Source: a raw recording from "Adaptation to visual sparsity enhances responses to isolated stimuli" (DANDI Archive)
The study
The authors image genetically targeted neurons of the motion-vision pathways in the optic lobe of living, head-fixed flies viewing light and dark patterns. They ask whether and how responses adapt to stimulus sparsity, that is, whether contrast changes are rare and isolated or dense.

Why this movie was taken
It is one of many recordings collected to compare neurons of the ON (brightening) and OFF (darkening) pathways; it was not chosen for what it shows and may be uneventful. Mi1 neurons, ON-pathway medulla cells, express GCaMP6f (brighter = more calcium) and the light-gated activator Chrimson (UAS-GC6f, UAS-ChrimsonR, R19F01) in a female 2-7 days old. One optical plane. Top: fluorescence, background-subtracted and smoothed. Bottom: change from each pixel's median in the clip (grey none, white brighter, black dimmer), smoothed more. The clip covers 0-59.29 s, starting about 6.0 min into a 10 min recording; 168 frames, each averaging three raw frames, about 0.36 s apart (rate inferred, approximate). Stimuli, activating light, their times and the spatial scale are not recorded. Speckle is photon noise; paired black and white edges may be tissue motion; faint stripes may be stray stimulus light. Motion and bleaching were not further corrected.

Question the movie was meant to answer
Does calcium in Mi1 neurons change during the visual stimulation experiment, where in the field, and when?

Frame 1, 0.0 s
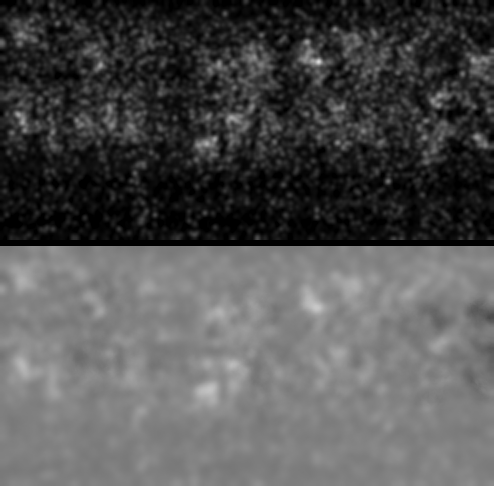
Mi1 neurons repeat once per column across the medulla, so each cell reports on roughly one point in visual space. Other work shows that photoreceptors drive lamina cells, chiefly L1, whose inhibitory glutamate signal is relieved when light increases. Mi1 then depolarises, calcium enters, and the cell passes the ON signal to T4 dendrites, where direction selectivity arises. GCaMP6f follows that calcium over a few hundred milliseconds, close to the frame interval, so brief responses will be blunted. Chrimson could depolarise these same cells directly, and the fly's own stimulus could also reach it, so a rise alone would not reveal its cause. The experiment asks whether Mi1 responses change when contrast steps are rare rather than dense.

Here, the Mi1 processes form patchy rows in two loose tiers above a dimmer zone, probably arbors in different medulla layers, since Mi1 branches mainly in M1, M5 and M9/10. Calcium is already uneven: several separate patches in both tiers sit above their clip median, while most of the neuropil is near it. This suggests that a subset of columns is active, though one noisy frame cannot separate evoked from spontaneous activity. The adjoining light and dark areas near one edge could be slight tissue movement.

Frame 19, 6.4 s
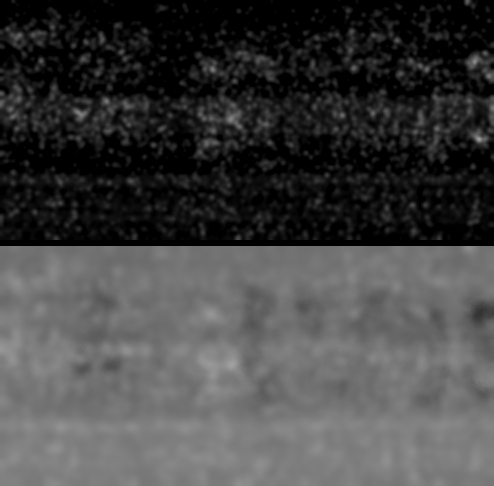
Calcium in Mi1 is changing mostly by groups of columns, with a smaller part shared across the medulla. A central group stays above its clip median for most of the time to about 6.0 s, most strongly in lower arbors on one side of the group, so the central patches in my first note were not single-frame noise. GCaMP6f would decay well within that time after one brief influx, so these cells probably receive sustained or repeated excitation. Columns at both ends of the imaged neuropil also rise, but on different courses. One outer edge builds from about 3.6 s, peaks at 4.6 s and stays raised to 6.0 s, while its immediate neighbours sit slightly below median. The opposite end group rises only at 4.6-5.3 s, then falls below median. Both rises span the tiers, as when depolarisation spreads along each Mi1 neurite through several medulla layers. Nearly every group dips together at 1.8 s, so not all drive is local; contrast, spontaneous activity or Chrimson could be the source.

At 6.4 s every group drops in a single frame, but full-width bands also cross the dim zone outside the arbors, probably stray light altering the background. I would not read this dimming as a synchronous fall in calcium alone, though the bands may mark a change in the display.

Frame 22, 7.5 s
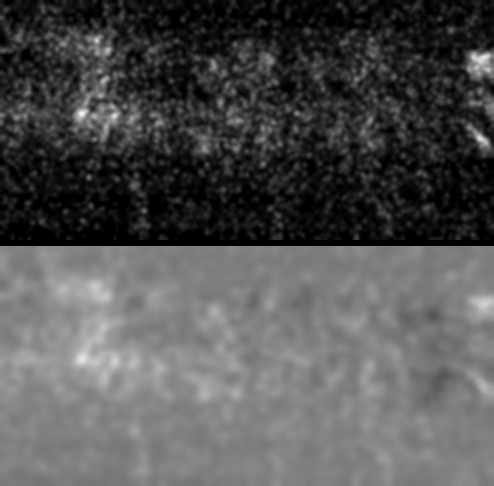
Calcium probably rises in a new group of Mi1 columns, on the side of the medulla away from the end group and just inside the outer edge that peaked at 4.6 s. The rise begins diffusely at 7.1 s and by 7.5 s fills both tiers along with the neurites linking them. A signal along the whole visible column fits one depolarisation spreading through each cell and opening its calcium channels, possibly after brightening relieves L1's inhibition; Chrimson or spontaneous drive remain possible. Most other groups gain signal in the same frame: the central columns recover modestly and the end group rebounds abruptly, while its neighbours stay below median. A change reaching much of the visual field about a second after the bands could do this.

Movement in depth could contribute: the arbors lose definition at about 7.1 s, then sharpen at 7.5 s as fine processes appear in the dim zone. These are probably the fibres joining Mi1 arbors to their cell bodies in the medulla cortex, because Mi1's own axon ends in M9/10 [PMC5991427]. The whole rise therefore cannot be credited to calcium. The dimming of 6.4 s outlasts the bands, so stray light alone does not explain it; falling calcium or a focus shift may contribute.

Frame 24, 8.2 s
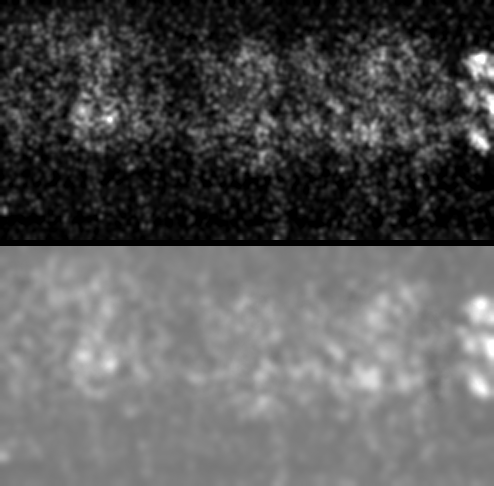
Calcium is now rising strongly in the far end group of Mi1 columns, as the high point of a rise that reaches nearly every group but not at the same time. The end group climbs steeply from 7.5 to 7.8 s and stays high at 8.2 s, with a third patch filling in between its two tiers. Those three levels could be Mi1's M1, M5 and M9/10 arbors, all loaded with calcium by one spreading depolarisation. The patches brighten largely in place, which argues against simple sideways drift, though a depth shift could still add to the signal.

The group on the opposite side peaks near 7.8 s and then eases. Columns between the centre and the end group keep rising through 8.2 s, most clearly in the lower tier, and the below-median strip beside the end group shrinks. The breadth of the rise, within about two seconds of the stray-light bands, suggests a visual display that began to drive much of the imaged field. Its staggering fits contrast reaching different columns at different times better than a uniform Chrimson pulse or a single focus change, but spontaneous activity remains possible.

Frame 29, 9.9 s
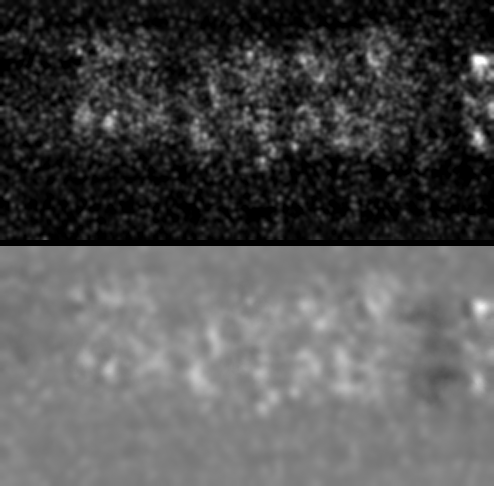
Mi1 calcium is withdrawing from the end group of columns while activity passes among the others, until most groups fall together at 9.9 s. The end group's middle patch drops first, at 8.5 s, and its lower patch declines gradually, but its upper patch holds high to 9.6 s and then loses more than half its excess in one frame. A fall that fast fits drive stopping, with calcium clearance and GCaMP6f decay setting the rate. The neighbouring strip, which had been shrinking, widens again and goes below median through the full column depth by about 9.2 s. Those cells may be losing a tonic calcium level, perhaps because local light decreased and L1's glutamate inhibits them again, or simply returning to rest.

On the opposite side, activity spreads toward the centre: by 9.2-9.6 s the lower tier resolves into a row of evenly spaced spots, probably arbors of neighbouring columns. Between centre and strip, activity moves from the columns nearer the strip, highest near 8.9 s, to a patch nearer the centre at 9.6 s. Orderly shifts of this kind fit moving contrast. The shared drop at 9.9 s, which includes the opposite flank, shows that the groups are not independent.

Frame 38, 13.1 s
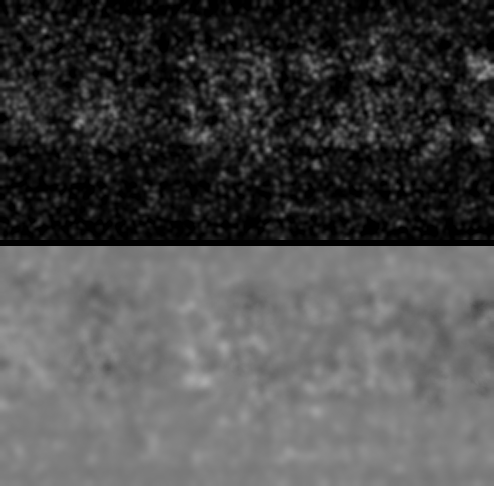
Mi1 calcium is falling back across most of the imaged medulla, again group by group. The end group nears its clip median by about 11.0 s, and the opposite flank by 11.4 s. Meanwhile two column groups, one near the centre and one between centre and strip, stay raised through both tiers and stand out as the others fall, until about 11.7-12.1 s. In the latter group the easing after 9.6 s was only partial, with a modest recovery at 10.7 s. Persistence over more than a second suggests continued or repeated drive, since GCaMP6f would otherwise decay. The strip beside the end group stays below median throughout.

Both raised groups fade by 12.8 s, and by 13.1 s only the central group stays modestly raised, while the end group and part of the opposite flank are below median. The end patches still fluoresce visibly, so they probably have high resting calcium or more reporter. Staggered loss of excitation, perhaps as local contrast changes, fits best. Faint bands cross the background at 13.1 s, so small differences in that frame should not be pressed.

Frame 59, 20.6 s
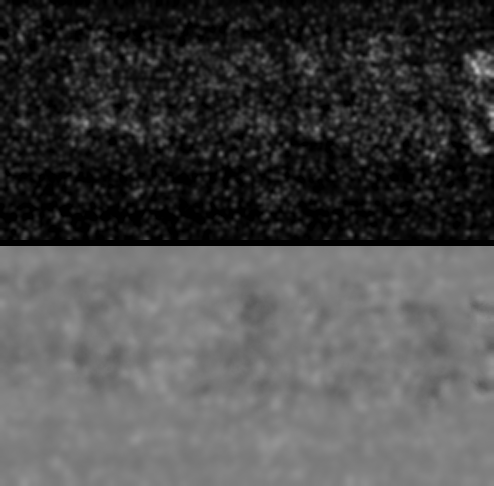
Mi1 activity dies away in the central columns, and the medulla enters a quiet spell. One central group is still active at 14.2 s, when its lower arbors and the neurites above them stand out. It remains raised at about 15.3-15.6 s, then largely fades by 17.0 s, so its drive outlasted the earlier general decline. The opposite flank brightens at 15.6 s, mostly in one lower-tier patch, and the end group rises briefly above its median at 16.0 s before falling back.

Neighbouring columns on the end-group side of the centre have been slightly below median through both tiers since about 12.4 s. After a partial recovery near 15 s they dim again, most deeply at about 19.2 s, and remain low at 20.6 s. This lasts too long to be indicator noise and is too local for a general focus change. L1's glutamate could be lowering tonic calcium during local darkening, but the median includes these cells' active periods, so they may simply be settling at rest. At 20.6 s, paired edges at the end group suggest slight tissue movement, so I would not read its patches, or the flank's new dimming, as calcium changes alone.

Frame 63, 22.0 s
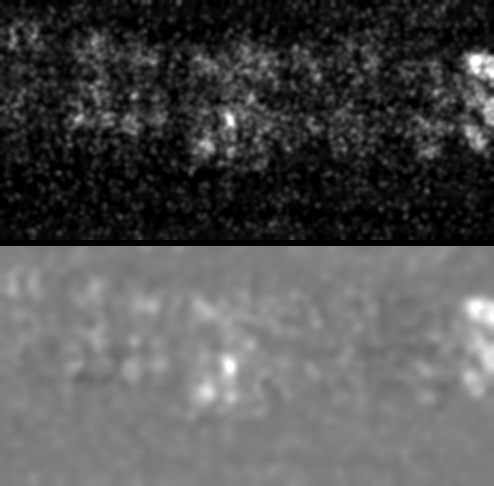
Calcium surges again in two separate sets of Mi1 columns, ending the quiet spell. Full-width bands of stray light cross the field at 21.3 s, 14.9 s after those at 6.4 s, and calcium rises within about 0.7 s in both cases, so a scheduled change in the visual display is a likely trigger. The end group begins in its upper patch at 21.7 s, and by 22.0 s all three patches are well above median, repeating the three-level pattern seen at 8.2 s and supporting one depolarisation spreading through each cell. The central group shows almost nothing until 22.0 s, when compact lower-tier spots brighten sharply with a weaker rise above. GCaMP6f can rise that fast if many calcium channels open together, as after a brief, strong excitation. The low columns beside the centre return to about median, so their state was reversible.

At the outer edge of the opposite flank, an upper-tier patch brightens by 21.7 s, before the centre. Brightening at different points in visual space could produce this uneven timing; Chrimson or spontaneous drive remains possible. Cells between the two groups stay near median at 22.0 s, so a focus shift is an unlikely cause.

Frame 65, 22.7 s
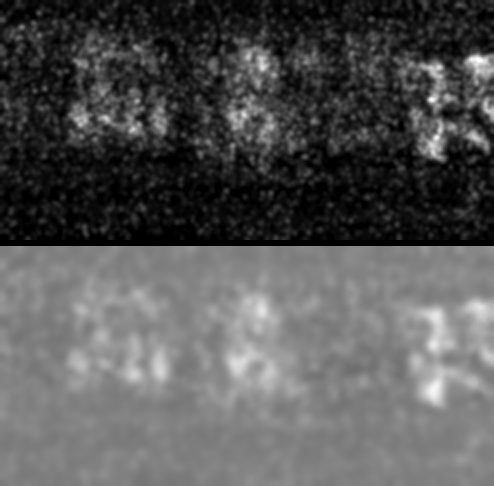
Mi1 activity is recruiting neighbouring columns within a second. The strip beside the end group, near its median when that group surged at 22.0 s, now rises through its full depth: patches appear in both tiers at 22.4 s, and by 22.7 s a bright neurite joins them. This fits a depolarisation spreading along each cell, about 0.4-0.7 s after the end group rose. The end group itself has eased, so excitation may be moving inward, as when a bright edge crosses adjacent points in visual space.

Near the centre, activity shifts the other way, from the spots seen at 22.0 s to columns on the end-group side, now raised in both tiers. The sharpest of those spots loses about a third of its fluorescence by 22.4 s but stays several times brighter than before the surge, so it was a real calcium rise and not a passing change of plane. A lower-tier row also brightens on the opposite flank. These opposing shifts argue against one sweeping edge or simple drift, while the near-median columns in between argue against a uniform Chrimson pulse. A display that starts many local contrast changes at once would fit better.

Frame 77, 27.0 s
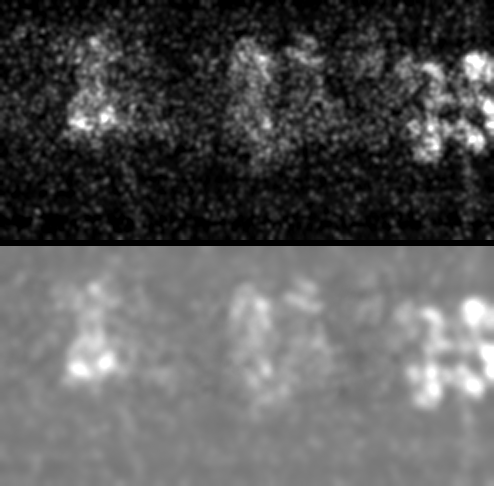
Mi1 calcium settles into a sustained state in three separate sets of columns. The end group and its neighbouring strip are both high by 23.4 s; the strip dips at about 23.8-24.5 s, then recovers, and both are strong through all tiers at 27.0 s. Excitation was therefore not handed inward, as I suggested at 22.7 s: the end group's fading was brief, and the two sets can be active together.

On the opposite flank, activity narrows by about 24.1 s from a broad row to two neighbouring lower-tier spots, probably arbors of one or two columns, joined to the upper tier by a neurite. They stay bright for about 3 s, so drive is probably continuous or repeated. The central columns peak around 23.1-24.9 s, then weaken, while a modest signal appears beside them by 27.0 s.

Columns nearer the strip stay near median, favouring local drive over uniform Chrimson. A faint process below the end group brightens from 25.6 s. It is probably the fibre to an Mi1 cell body, since Mi1's axon ends inside the medulla, and calcium in the active cells could be reaching it.

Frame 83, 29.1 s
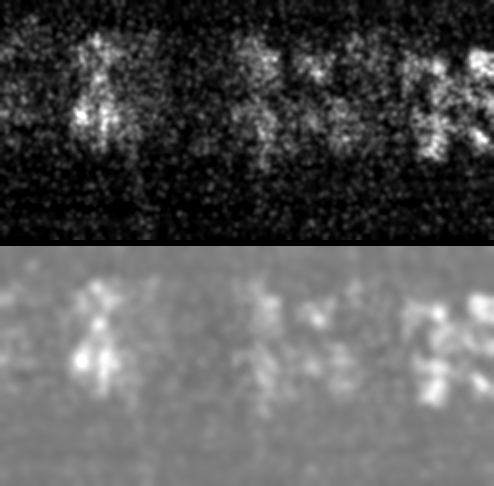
Calcium in the end group of Mi1 columns is starting to decline, while their neighbours stay active, so excitation is weakening first in one set of cells. The end group is brightest at about 27.7 s; its middle patch then drops sharply at 28.0 s and keeps falling to 29.1 s, whereas the upper patch fades less. The adjacent strip eases only slightly and still glows through all its tiers. It has now been high for several seconds, longer than GCaMP6f decay alone would allow, which supports continuing drive.

On the opposite flank, the paired lower spots soften at 28.0 s, then recover from 28.4 s and are bright again at 29.1 s along with the neurite and upper arbor, as a renewed depolarisation of whole cells would do. Columns beside the centre, toward the strip, follow the same course: raised at 27.0-27.7 s, weak at 28.0 s, then raised again in both tiers by 29.1 s. A dip shared by separate groups hints at a common pause in the input, though local contrast or spontaneous activity could also be responsible. The arbors shift slightly toward the end group at 29.1 s, so movement may carry part of that group out of view.

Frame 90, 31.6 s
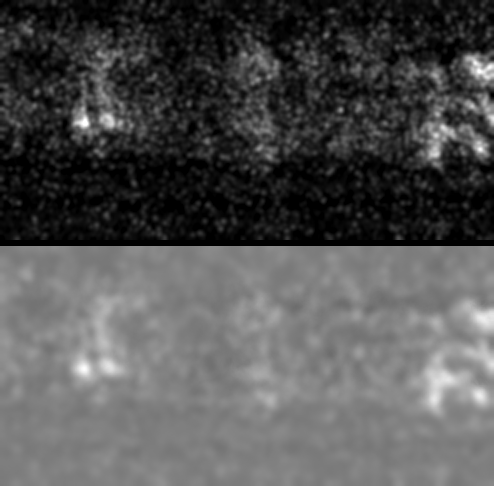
Mi1 calcium is draining from most active columns, slowly and almost together, rather than one group handing over to another. The patches between centre and strip are strongest at about 30.2-30.5 s, in both tiers, then fade to near median by 31.2-31.6 s. The central group weakens alongside them, and the strip follows, losing its upper arbor but keeping much of its lower tier. A decline over about a second or more is slower than GCaMP6f decay alone, so excitation is probably tapering, perhaps with local contrast.

On the opposite flank, both the upper arbor and the paired lower spots lose roughly a third to a half of their excess, but the brighter spots and a thin neurite remain visible. The arbors also shift slightly deeper at 31.6 s, so small differences between tiers may reflect a changed plane.

The end group does not decline steadily: after a low at 29.8 s all three patches recover by 30.5 s, and the middle one stays up to 30.9-31.2 s. They then ease to about 13 s-old levels of the earlier fall, still well above median, so some drive probably continues there.

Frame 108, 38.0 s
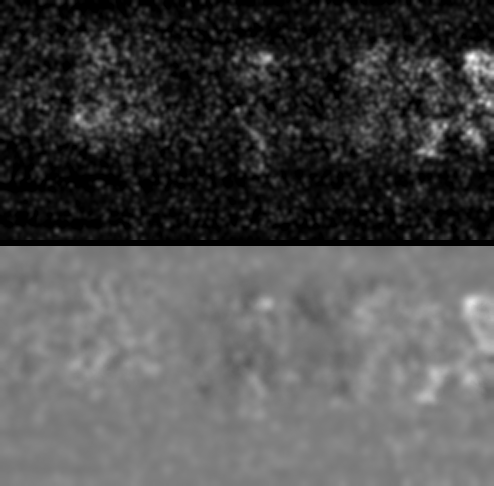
Mi1 calcium recovers in the end group and its neighbouring strip, then drops across several column groups. Both sets weaken to about 33.4 s, when the end group is near median, then climb until the strip glows through its full depth at 35.9-36.9 s and the end group's three levels are bright. This shared rise over 2-3 s suggests excitation building in neighbouring columns, probably from local contrast. On the opposite flank the paired spots, neurite and upper arbor also re-brighten by about 35.5 s, so continued or repeated drive fits better than lingering calcium.

Bands of stray light cross the field again at 36.2 s, 14.9 s after those at 21.3 s. The centre then reaches median by 36.9 s, the opposite flank's pair fades by 37.3 s, and the strip and end group fall from 37.3 s. In another fly of this study, without Chrimson, Mi1 calcium steps fall on the same 15 s grid counted from the start of the recording. The display therefore probably switched, and visual input explains the long active period better than Chrimson or spontaneous drive.

By 38.0 s the strip has faded and parts of the centre are below median. A thin oblique neurite newly visible there suggests a changed plane, which could exaggerate the loss.

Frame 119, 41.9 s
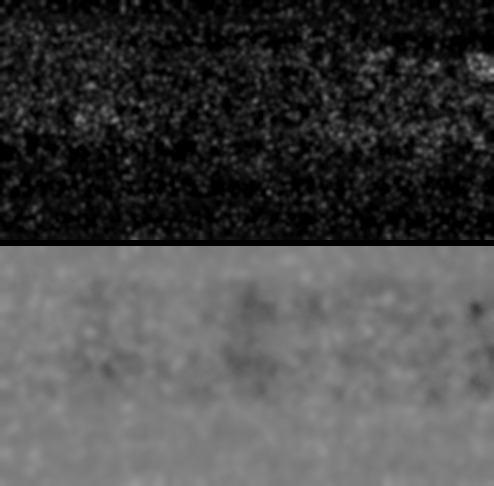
Calcium is ebbing from most Mi1 columns, leaving the imaged medulla in its broadest quiet state so far. The end group loses its excess by 38.7 s, lingers near or just above median to about 40.8 s, then falls below it in all three patches by 41.5-41.9 s. The neighbouring strip tapers more slowly, its lower patch surviving in place to about 40.5 s. Only columns at the outer edge of the opposite flank rise, at 38.3-39.4 s, mainly in the lower tier, and they fade by 39.8 s. Because the strip's patch barely moves meanwhile, sideways drift is an unlikely cause, and brief local excitation is more plausible.

The central columns stay below median through both tiers from 38.7 s, even after the oblique neurite disappears, so a passing plane change does not explain their loss. By 41.9 s they have come down to the level they held in the quiet spell around 19 s. They have therefore probably returned to rest as visual drive ended, and nothing here requires active suppression by L1. The arbors, although dim, keep their pattern at 41.9 s, so the last drop is probably a real loss of calcium.

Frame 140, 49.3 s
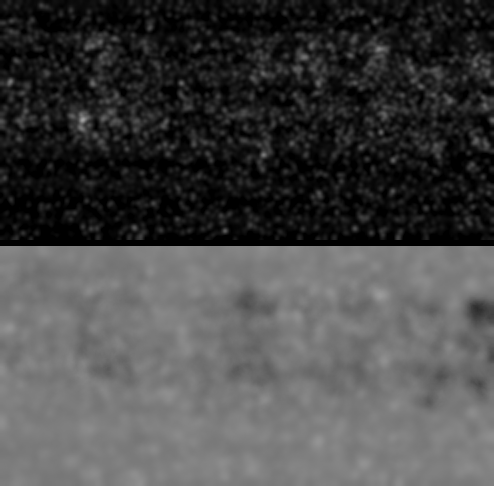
Calcium surges in the end group of Mi1 columns and then collapses, while most other columns stay quiet. The group recovers to about median at 43.3 s, is strong in all three patches by 44.4 s and is still high at 45.4 s. By 46.2 s the excess has gone. Their joint rise and fall again fits one depolarisation reaching every layer. The neighbouring strip gains only weak patches at 43.3-44.4 s and loses them while the end group is still high, so the drive is probably local, from contrast or spontaneous activity, rather than uniform Chrimson. The patches change shape at 45.4 s, so movement may contribute.

From 46.9 s the end group's upper and middle patches fall further, to below their level before the surge, and remain there through 49.3 s. This undershoot is better evidence of lowered calcium than a dip below the median alone. Local darkening acting through L1, or reduced excitability after activity, could cause it, though these cells lie at the edge of view. The central columns, by contrast, have stayed low through both tiers for about ten seconds, with part of the opposite flank's lower tier. Their level resembles the earlier quiet spell, so they are probably at rest.

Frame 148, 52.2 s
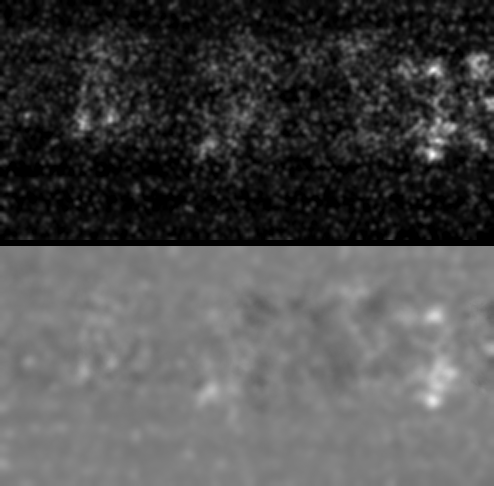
Calcium in Mi1 surges in the strip beside the end group, ending the quiet spell there. The end group recovers first: its patches are still below median at 50.4 s, then come up to just below it from 50.8 s. At 51.5 s stray-light bands cross the field again, about 15 s after those at 36.2 s, so the display has probably switched once more, and the strip responds within a second. It rises faintly at 51.8 s, and by 52.2 s bright upper and lower patches are joined by a neurite, as expected if one depolarisation opens calcium channels along whole cells. At 43-46 s the end group surged while the strip barely responded. That these neighbours can each lead suggests separate local drive, probably contrast at different points in visual space.

A lower-tier patch near the centre also rises at 52.2 s. Two spots on the opposite flank are visible, but they are only about at their median, so they mostly show bright resting arbors. Columns between centre and strip stay low, which argues against uniform Chrimson. The field holds its place, so the strip's rise is probably calcium.

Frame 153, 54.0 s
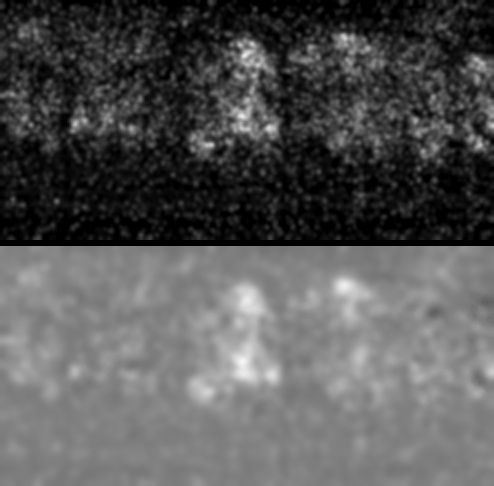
Calcium now surges in the central Mi1 columns after their long low spell, and at 54.0 s nearly the whole imaged medulla joins in. The strip stays raised to 52.9 s, then drops sharply by 53.3 s, as expected after a brief excitation. The central columns begin to rise at 53.3 s, are strong in both tiers by 53.6 s, and at 54.0 s fill the connecting neurites while a neighbouring lower patch is recruited. Their low calcium was therefore reversible, not bleaching. Because the strip falls as the centre climbs, the drive to these two is probably local.

Columns between centre and strip brighten in the upper tier from 52.5 s, with only weak lower signal until 54.0 s, so calcium may be layer-restricted there, or the plane may miss their lower arbors. At 54.0 s both outer and inner parts of the opposite flank, the strip and two of the end group's patches also rise within a single frame, while the dim zone stays flat. Stray light is therefore unlikely, and the field does not shift sideways. A full-field brightening would fit this shared step; a Chrimson pulse or a focus change cannot be excluded. The flank's paired spots were close to median until then.

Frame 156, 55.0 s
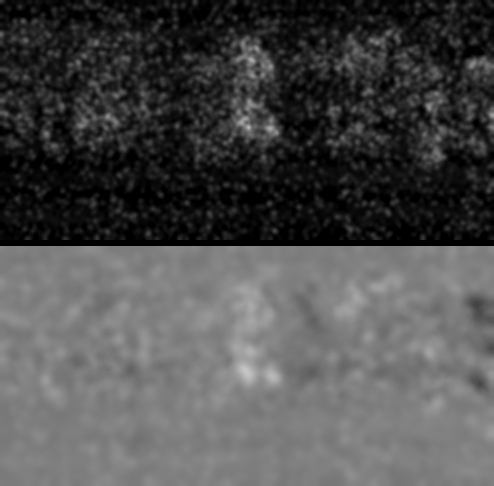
Calcium is starting to fall in the central Mi1 columns after about 1.5 s of strong activity. Both tiers stay high through 54.7 s, then weaken by 55.0 s, the upper arbor more than two lower spots. Excitation has probably eased, leaving calcium clearance and GCaMP6f decay to set the fall. The lower patch recruited beside them at 54.0 s is nearly gone, so its activation was brief.

The end group moves the other way earlier: all three patches drop below median at 54.3 s and stay there while the centre is still active. A loss in every layer fits reduced excitation of whole cells, perhaps by local darkening, though these cells lie at the edge and a small shift could exaggerate it.

The diffuse rise on the opposite flank and between centre and strip lasts through 54.3 s, then mostly fades. Arbors blur from 54.7 s, so a focus shift may deepen this decline, but it would not explain the end group's earlier drop so easily.

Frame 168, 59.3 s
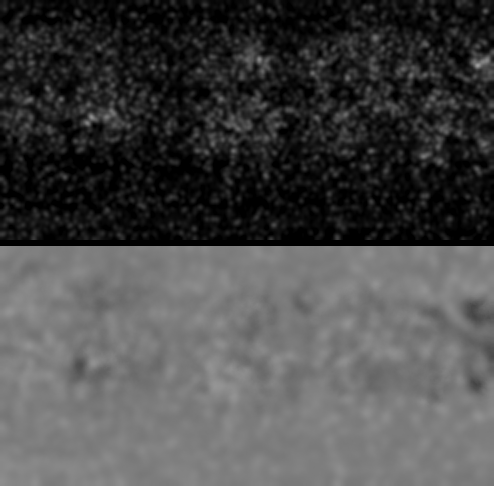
Mi1 calcium falls away from the central columns, but two further shared rises come before the medulla quietens. Both central tiers brighten again at 55.7 s, with a weaker rise between centre and strip, so the fall at 55.0 s was only a pause, unless the plane had briefly shifted. By 56.4 s most of the lower arbor's excess is gone and only small spots and a thin neurite remain, a loss fast enough for drive ending and GCaMP6f decaying. The strip rises through both tiers at 56.4 s, just as the centre falls, so some drive remains local.

Signal then returns widely at 57.9 s and peaks at 58.2 s: the outer edge of the opposite flank, both sides of the centre, the strip and the end group all rise, then fall together by 58.6 s. With the rises at 54.0 and 55.7 s this makes three, about 2 s apart. At the same frame count another fly, without Chrimson, shows a Mi1 rise in all columns, the first of a train about 2 s apart. Repeated full-field brightening is therefore the likeliest cause, and Chrimson is not needed.

The end group drops again by 58.9 s. At 59.3 s arbors dim and blur, and paired edges mark the opposite flank, so movement probably exaggerates the final quiet.

